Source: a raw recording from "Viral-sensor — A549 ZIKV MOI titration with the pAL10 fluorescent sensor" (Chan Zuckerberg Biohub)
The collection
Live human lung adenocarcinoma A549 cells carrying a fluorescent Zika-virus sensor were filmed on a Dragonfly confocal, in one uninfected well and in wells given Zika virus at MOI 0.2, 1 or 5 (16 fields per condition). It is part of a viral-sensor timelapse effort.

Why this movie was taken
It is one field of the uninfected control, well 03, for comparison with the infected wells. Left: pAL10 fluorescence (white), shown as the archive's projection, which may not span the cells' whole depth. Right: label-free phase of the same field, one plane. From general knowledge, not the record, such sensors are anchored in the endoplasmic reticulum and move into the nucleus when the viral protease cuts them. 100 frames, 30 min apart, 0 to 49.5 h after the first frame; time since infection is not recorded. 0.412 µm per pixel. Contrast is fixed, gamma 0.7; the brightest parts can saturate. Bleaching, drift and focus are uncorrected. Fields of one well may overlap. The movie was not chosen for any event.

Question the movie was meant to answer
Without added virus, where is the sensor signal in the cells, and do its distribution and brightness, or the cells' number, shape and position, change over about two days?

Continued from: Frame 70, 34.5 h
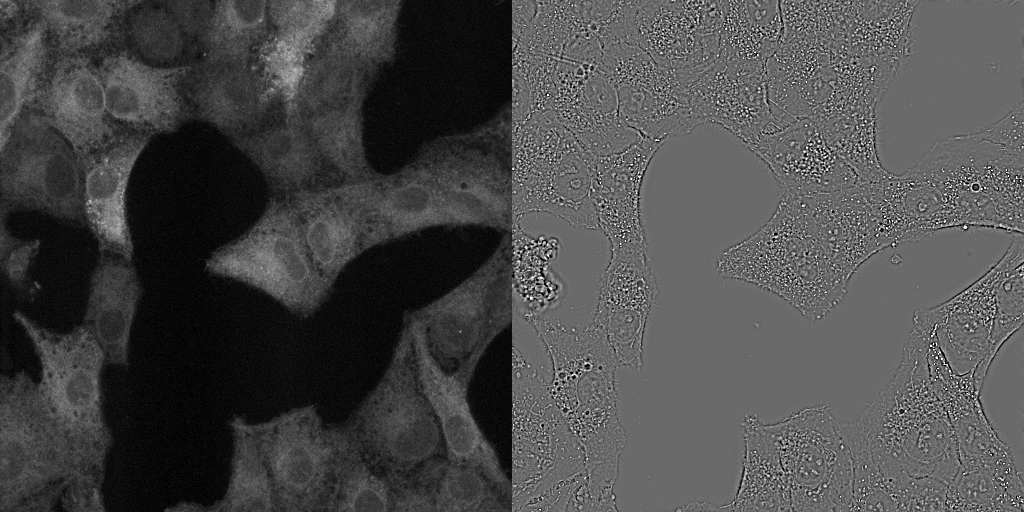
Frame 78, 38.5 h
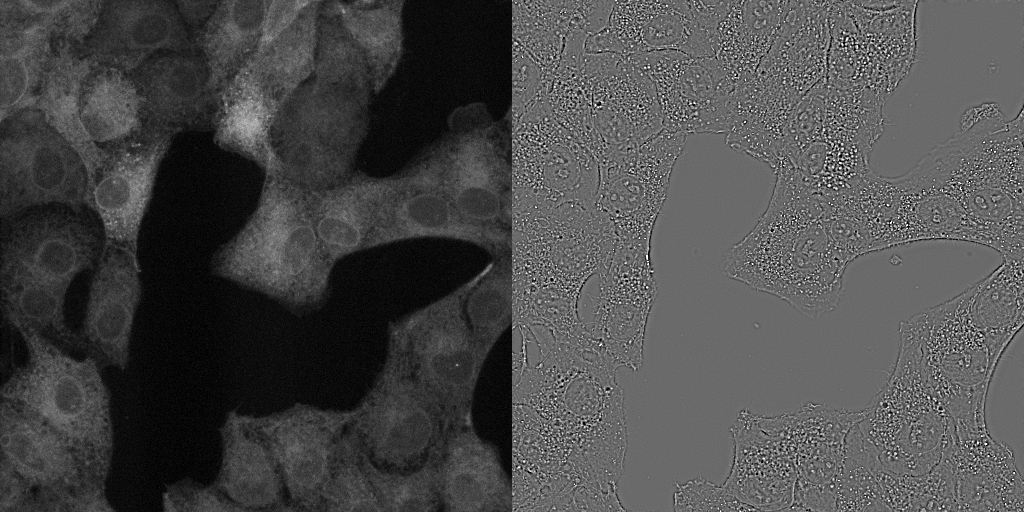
The long-rounded faint cell in the left-hand group survived: it was still compact at 35.0 h, had flattened against its neighbours by 36.0 h, and from 36.5 h its territory holds two dim nuclei, sensor-rimmed by 38.5 h. It probably exited a mitosis prolonged to about five hours, its blebbing belonging to that exit; with no clear boundary between the nuclei, two daughters or one binucleate cell are both possible. Its spreading reduced the enclosed hole to a crescent.

Below it, another left-hand cell divided quickly: it was compact around a dark bar at 37.5 h, leaving many retraction fibres, and two bodies lay there at 38.0 h. At 38.5 h one daughter has an uneven nucleus with a small sensor-rimmed ring beside it, probably a micronucleus from a missegregated chromosome.

The punctate cell put out a brief, bleb-like protrusion at 35.0 h, then broadened and extended upward along the free edge. Its cytoplasmic puncta became less prominent while its rimmed nucleus kept a speck, so the two may be separate structures.

The bright granular upper-island cell crawled down to the gap. Nearby, a compacting cell carries granular sensor beside and partly across its nuclear outline at 38.5 h, probably overlying ER rather than cleavage. In the bottom cluster, the slender cell withdrew its long process by about 36.5 h.

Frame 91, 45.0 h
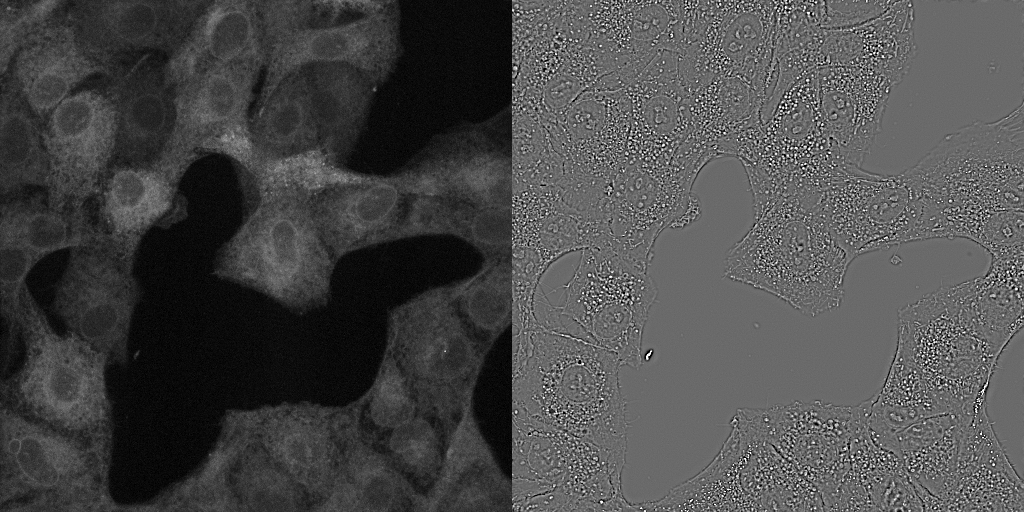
The groups are now linking into a more continuous sheet, while contraction still opens gaps inside it. By 40.5 h the bottom cluster had joined the left-hand group, closing off the lower end of the open space. The bright granular cell stretched into an arc along the gap's upper rim by 42.0 h, then extended a tapered process outward over or between its neighbours. At 45.0 h most of its bright sensor lies beyond the rim, probably because the body followed that front.

A large bottom-cluster cell rounded by 42.0 h around a dark bar, probably a metaphase plate, and was two daughters by 42.5 h that re-spread with dim nuclei. The left-hand enclosed hole all but closed between 41.0 and 42.5 h, then reopened from 43.0 h to roughly 340 µm² at 45.0 h, with fibres spanning it as the narrow dim cell drew its flank away, so cell pulling can undo closure.

The small rimmed ring beside the recently divided left-hand cell's nucleus persists, fitting a stable micronucleus. The compacting granular cell showed a clear rimmed nucleus by 40.5 h, supporting overlying ER rather than cleavage. The pointed cell's outer daughter still has a lobed nucleus, and the punctate cell, now compact and ruffling, keeps its nuclear rim.

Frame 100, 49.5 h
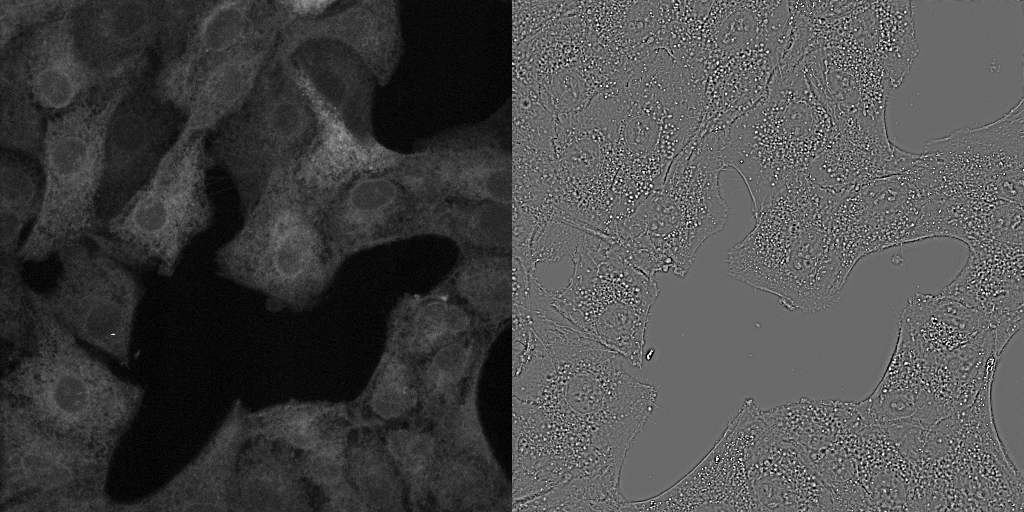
Division and crawling continue to the end of this control, and the sensor never leaves its uncut pattern for long. In the bottom cluster a cell was round at 46.0 h and two daughters by 46.5 h, while a second pair, already divided by 46.0 h, was flattening. By 49.5 h these cells have re-spread, and rimmed nuclei can be picked out among them.

The punctate cell spread down the gap's edge. A bright wedge on the upper rim dispersed by 48.0 h, leaving fine strands that run to this cell, so the wedge may have been its retracting process rather than part of the bright granular cell. That granular cell repolarised, sending a narrowing arm up between or over its neighbours by 49.0 h. In the left-hand group, the enclosed hole shrank, partly as the cell above it extended downward.

Thus two days of growth, mitosis and contact remodelling produced no sustained nuclear filling in cells that could be followed. That supports low spontaneous release, but cannot show how the sensor responds to virus.

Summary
The pAL10 sensor, probably ER-anchored, fills the cytoplasm as a mesh and rims dimmer nuclei, the uncut pattern expected without viral protease. At 0 h the cells formed small islands covering about a third of the field. They crawled by protrusion and rear release, reversing polarity and opening and rebuilding contacts, and divided throughout: about nineteen divisions can be made out, including pairs by 2.0, 7.0–7.5, 10.0–10.5, 13 and 15 h, a burst at 20–25 h, and more at 27, 32, 38, 42 and 46 h. In many mitoses sensor surrounded a dark centre or bar, probably chromosomes and spindle excluding ER; the bright cell rounded at 23.5 h had rimmed daughter nuclei by 25.5 h. The pointed cell probably divided at 6.5–7.0 h, bridged to the upper island by about 28 h, divided again around 32 h and re-spread along its retraction fibres. By 40.5 h the bottom cluster had joined the left-hand group. At 49.5 h the islands form a gapped sheet covering about three quarters of the field, still crawling. Adhesion, contractile tension and division together shaped it, while interphase nuclei kept their rims.

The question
Largely answered for this field. Location is clear: sensor is cytoplasmic and perinuclear, and nuclei sampled at 0, 26.5 and 49.5 h are about 0.65–0.85 times as bright as the sensor around them. Its distribution changes only transiently, through mitosis, retraction, cell overlap and puncta; no followed cell showed sustained nuclear filling. In a field infected at MOI 5 in the same collection, many nuclei fill to near saturation by about 24 h, so such filling would have been visible here. Cell number clearly rises, covered area grows from about 33% to 74%, and shapes shift from isolated, tapered cells to broader, contacting ones. Mean brightness of the covered area falls by about 45%, while signal summed over the field rises by roughly a quarter; two other fields of this well also dimmed per area, by about 27% and 47%. Bleaching, focus, thinning, division and mixed expression cannot be separated. One well, with cells entering and leaving, cannot give a background rate.

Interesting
1. A faint left-hand cell stayed round from about 29.5 to 33.5 h, blebbed heavily at 34.0–34.5 h, then flattened; two nuclei lay in its territory from 36.5 h. Prolonged mitosis, perhaps ending without cytokinesis, is likely, but binucleation is uncertain. Chromatin and membrane markers, filmed every few minutes, would test it.

2. Discrete sensor specks lay over the nucleus of the vacuolated cell, moved with it and vanished at mitosis around 21 h; others appeared in a bright cell's daughter after 24 h. They could be nuclear bodies or perinuclear aggregates, and could confuse automated scoring. Their occurrence is fairly certain, their location not. Confocal stacks with lamin and nuclear-body stains, plus a cleavage-resistant sensor, would help.

3. A left-hand cell that divided at 37.5–38.0 h left a daughter with a small sensor-rimmed ring beside its nucleus, still there at 47.0 h. A micronucleus is likely, since ER-derived membrane wraps missegregated chromosomes (PMC9066052), but no chromatin was labelled, so a vacuole or nuclear bleb is not excluded. A DNA dye with a lamin stain would decide, and counts across fields would show whether it is more than one event.

